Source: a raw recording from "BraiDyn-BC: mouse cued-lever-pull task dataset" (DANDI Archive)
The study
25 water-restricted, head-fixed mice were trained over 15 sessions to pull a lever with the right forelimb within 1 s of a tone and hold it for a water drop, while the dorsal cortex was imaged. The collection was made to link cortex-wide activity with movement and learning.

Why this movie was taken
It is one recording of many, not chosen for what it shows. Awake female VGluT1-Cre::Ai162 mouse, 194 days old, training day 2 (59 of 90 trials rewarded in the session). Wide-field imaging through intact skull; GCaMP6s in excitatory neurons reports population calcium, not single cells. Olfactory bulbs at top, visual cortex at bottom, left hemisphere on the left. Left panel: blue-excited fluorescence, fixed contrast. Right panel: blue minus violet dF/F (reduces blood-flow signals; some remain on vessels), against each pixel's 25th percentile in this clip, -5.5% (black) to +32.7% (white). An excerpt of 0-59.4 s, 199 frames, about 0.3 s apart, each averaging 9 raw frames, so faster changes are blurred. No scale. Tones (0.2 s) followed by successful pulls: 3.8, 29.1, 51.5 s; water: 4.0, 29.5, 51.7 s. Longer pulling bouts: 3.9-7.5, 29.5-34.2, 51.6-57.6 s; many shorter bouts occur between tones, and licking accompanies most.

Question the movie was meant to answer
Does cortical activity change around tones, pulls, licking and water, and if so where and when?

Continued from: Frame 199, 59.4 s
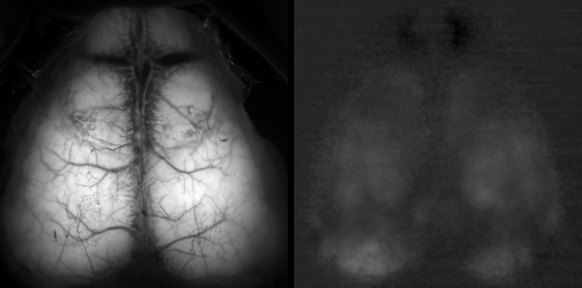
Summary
Excitatory neurons across the dorsal cortex fire in linked bursts, reported by GCaMP6s calcium that outlasts the spikes. Every recorded pull bout except the brief one at 8.7 s has a burst, cued or not. At most pull onsets anterolateral frontal cortex peaks first, then probable forelimb and medial parietal cortex, which stay active while pulling lasts (through 33.6 and 56.1 s in the long bouts). In the briefest bursts (25.5-26.7, 44.7-45.6 and 47.4-48.6 s) the frontal peak is largest and posterior areas follow. A motor command followed by touch and posture feedback would produce this order, though corticocortical spread could too.

In several still periods medial frontal and retrosplenial neurons are active while limb cortex is low (17.1, 28.8, 36.3 s). The same midline areas also rise at the start of the rewarded pulls, ahead of lateral cortex, then drop out. Over 2 s periods, forelimb calcium follows the body-movement sensor closely (r = 0.90), and the midline-minus-limb difference runs opposite (r = -0.85).

Blood-flow signal flashes on the midline veins as most pulls begin and may inflate the broad rises there. The vessel pattern hardly shifts, so motion is not the likely cause of the frontal peaks.

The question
Largely, for movement; not for tone, licking and water separately. Anterolateral frontal, lateral and limb cortex rise at rewarded pulls (4.8, 30.0 and 52.2 s) and at uncued pulls (11.4, 18.9, 38.4 s), so tone and water are not required. The 47.7 s burst precedes a pull at 48.2 s with no lick contact, so licking is not required either. The forelimb focus is often stronger on the left, opposite the pulling limb (4.8, 12.6, 54.6 s), but not always (39.0 s), so posture or the left limb probably contributes.

No sharp tone response stands out at 29.4 s, but 0.3 s averaging could hide one. In another mouse of the dataset, seven missed tones gave no average rise in the areas measured. Midline activity precedes the second tone (28.8 s), so that tone did not cause it; before the third it is barely above its surround. Tone, pull and water fall within about half a second, so three successful trials cannot separate them.

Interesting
1. The olfactory bulbs lag frontal cortex by about 0.9 s and often brighten as it collapses (24.9, 39.9, 45.6 s). Four other recordings show a lag in the same direction. Blood flow is an unlikely cause, because the estimated violet signal hardly changes there. Sniffing tied to each movement could drive them. Fairly sure of the lag, unsure of the cause. Record breathing, then repeat with a nostril blocked.

2. Medial frontal and retrosplenial cortex are active in stillness and again at movement onset, then fall silent while pulling continues. They may mark waiting and the switch into action. Moderately sure of the pattern, not of its role, since veins lie close by. Compare many still periods that do and do not end in a pull, using pupil and body video.

3. Three frontal bursts (25.8, 44.7, 47.7 s) are the largest in the clip, under 0.8 s wide and symmetric, each with a short uncued pull within about half a second. Brief motor commands are the likely reading, but interictal-like events in some GCaMP6 lines look similar (PMC5604087). Low to moderate confidence. Record field potentials there alongside the imaging.

